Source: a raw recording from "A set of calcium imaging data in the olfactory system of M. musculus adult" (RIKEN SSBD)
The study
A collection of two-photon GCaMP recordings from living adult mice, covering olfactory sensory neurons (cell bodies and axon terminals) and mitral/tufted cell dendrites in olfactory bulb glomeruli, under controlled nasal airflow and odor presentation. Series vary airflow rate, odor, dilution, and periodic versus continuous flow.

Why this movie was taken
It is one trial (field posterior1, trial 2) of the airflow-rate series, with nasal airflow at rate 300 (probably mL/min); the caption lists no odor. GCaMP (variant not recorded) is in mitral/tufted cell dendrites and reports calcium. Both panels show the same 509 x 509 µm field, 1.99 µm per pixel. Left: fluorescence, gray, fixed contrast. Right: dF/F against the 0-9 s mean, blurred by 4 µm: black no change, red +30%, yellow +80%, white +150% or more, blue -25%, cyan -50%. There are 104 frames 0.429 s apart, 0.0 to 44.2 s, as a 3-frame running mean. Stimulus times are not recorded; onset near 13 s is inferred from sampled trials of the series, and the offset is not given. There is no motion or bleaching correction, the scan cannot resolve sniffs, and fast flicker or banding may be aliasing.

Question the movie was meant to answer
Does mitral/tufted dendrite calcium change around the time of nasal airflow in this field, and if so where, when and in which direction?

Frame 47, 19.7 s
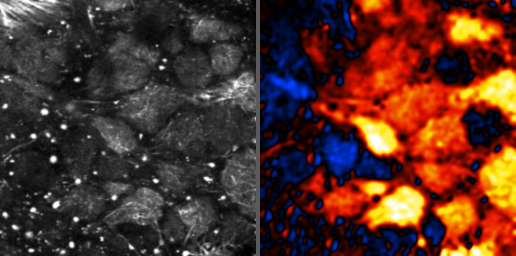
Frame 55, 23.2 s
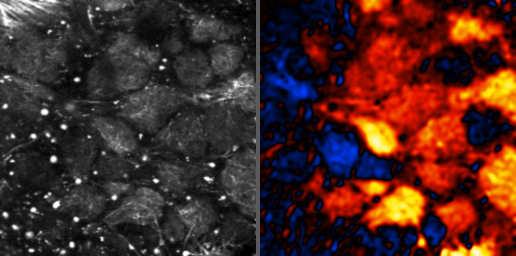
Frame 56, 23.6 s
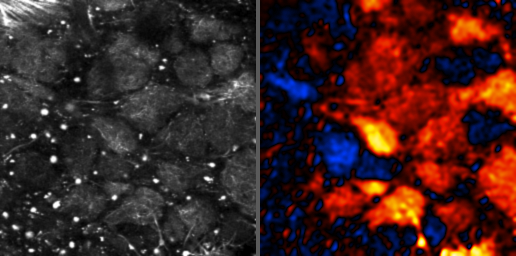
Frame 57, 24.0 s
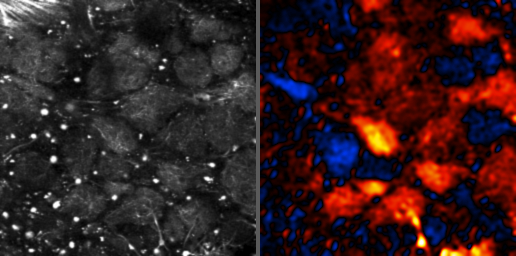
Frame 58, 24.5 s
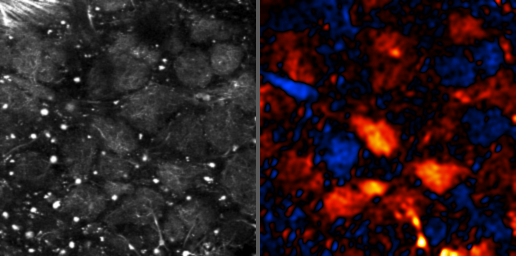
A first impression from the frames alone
A rhythm near 2 Hz may continue in one glomerulus after the common drive ends. Seen (earlier notes): driven tufts cycle about every 3 s, and later-scanned rows peak later by about 2.5 s over the field height. Inference: with frames every 0.429 s, the direction and size of that row delay fit about 2 Hz and argue against about 2.7 Hz, which would reverse the delay. After most glomeruli fall, the long-lasting one peaks near 24.9, 27.7 and 30.5 s, about 2.8 s apart, which would correspond to a nearly unchanged fast rate. If it is the same rhythm, breathing is a likelier pacemaker than pulses in the airflow. Three peaks are few, and a true slow oscillation remains possible.

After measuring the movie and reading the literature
Slow airflow cycling is an aliased 2 Hz rhythm
In one recording, 11 of 12 glomeruli that seemed to pulse every 3 seconds during nasal airflow showed a top-to-bottom timing shift, the sign of a rhythm near 2 per second seen through a slow scan, while three later bumps in one glomerulus could not be shown to continue that rhythm.

What cannot be tested comes first. There are no line times, unaveraged frames, breathing or flow records, or other movies, so the pacemaker and repetition are untested. The available test of a continuing 2 Hz rhythm came out against it, weakly.

During airflow most driven mitral/tufted glomeruli seem to pulse every 3 s from about 17 to 23 s. The scan supplies a clock: lower rows are read later, so a fast rhythm seen by slow sampling shifts in phase down the image and not across it. Among 12 driven glomeruli measured, 11 shift later down their own rows, with a pooled gradient of +0.60 cycle per field (0.45-0.75) and 0.0 (-0.2 to 0.2) across columns. In four undriven windows only 3-6 of 12 favour that gradient. A true 3 s oscillation or one at 2.67 Hz would shift the other way. The fitted 0.32-0.345 Hz then implies about 2.0 Hz. Against this, one glomerulus goes slightly the other way, gradients range up to +1.85, and a few have column gradients. The delay, about 1.8 s over the field rather than 2.5 s, requires scan dead time that is not recorded.

The single late glomerulus does brighten near 24.9, 27.5 and 30.5 s, and random halves of its pixels agree (r = 0.994). But the 3-frame mean and detrending make ordinary fluctuations look periodic: 32% of undriven windows and 16-42% of surrogates fit a tone as well. The first bump also falls at an offset transient seen in neighbours. Its row phase, +0.80 when driven, is -0.50 afterwards, and the lower half leads rather than lags. With temporal noise, a true 2 Hz signal could look so in 13-16% of simulations, so this leans against continuation without excluding it. Of 10 regions active after offset, only 2-4 favour 2 Hz. Even peak spacing and an amplitude above baseline are the points in favour of a rhythm.

Programmed pulses near 2.0 Hz seem likelier than breathing (inference), although breathing at 2-4 Hz is normal in anesthetized rodents. The nearest known result opened is that simulated nasal airflow imposes its rhythm on the rat bulb; artificial inhalation of clean air also drives mouse mitral/tufted calcium. What remains new is a methods reading of one movie. The 3 s cycle is a product of sampling, as the record itself warns, and the late rhythm is not established.

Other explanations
1. The same roughly 2 Hz rhythm continues in the late glomerulus through breathing or an internal pacemaker. For: similar apparent period, near-even spacing. Against: reversed row phase in it; 2-4 of 10 active regions favour 2 Hz. About 10%.
2. A true slow oscillation near 0.35 Hz there. For: row phase compatible with about -0.1; spatially coherent. Against: three cycles only, regularity not above chance. About 11%.
3. A shift to about 2.7 Hz after offset. For: predicted -0.84 lies inside the interval. Against: needs a mirror-image frequency jump. About 4%.
4. Driven phase: a true slow wave or latencies fixed per glomerulus. For: the all-row phase plot looks stepped and glomeruli disagree in gradient size. Against: gradient within 11 of 12 glomeruli, none on average across columns. About 5%.
5. Driven phase at about 4.3 Hz: about 4%.
6. Motion: shifts SD 0.06-0.15 pixel, no dominant 0.34 Hz after offset; small 0.34 Hz components (0.025-0.036 pixel) before airflow in the lower bands are the contrary measurement. About 1% for the driven part.

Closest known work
Nearest opened: PMC3027679 (passages): double tracheotomy and simulated nasal airflow in rats; nasal airflow itself imposes a respiratory rhythm on bulb activity. Same: rhythmic airflow drives mitral/tufted cells. Differs: electrophysiology in rat, no after-airflow glomerulus. Left as new: only the line-timing reading of this movie, a methods point; no new biology is established.
PMC6597857 (passages): artificial inhalation, two-photon GCaMP, double-tracheotomized mice, clean-air responses; mentions 2 Hz inhalation in other work. Differs: 0.25 Hz, no persistence claim in the passages read.
PMC7378796 (passages): sniff-locking of OSNs and mitral/tufted cells; breathing 2-4 Hz in anesthetized rodents.
PMC13116878 (passages): cites Iwata 2017 for airflow-responsive mitral dendrites in about 80% of glomeruli.
PMC3610170 (passages): sniff timing inferred from global mitral/tufted fluctuations at 4-8 Hz frame rates.
PMC3432043 (opening only in a check, not opened): respiration-related slow oscillations in rat mitral/tufted cells.

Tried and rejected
Phase against row over all driven tissue: stepped, could be glomerulus identity; replaced by within-glomerulus tests. Pooled standard error of a check: too narrow because glomeruli disagree; replaced by resampling glomeruli. Peak spacing as proof: rejected by surrogates and undriven windows. Spatial bootstrap with 0.1-0.3% of draws favouring 2 Hz after offset: ignores temporal noise; with it 13-16%. Puncta motion as a breathing record: none usable. Onset by row: confounded by glomerulus latency. Processing: the 3-frame mean and detrending can make late bumps look periodic; slow frame sampling produces the 3 s appearance itself; neither a temporal mean nor a small blur creates a row delay, and undriven windows show none.

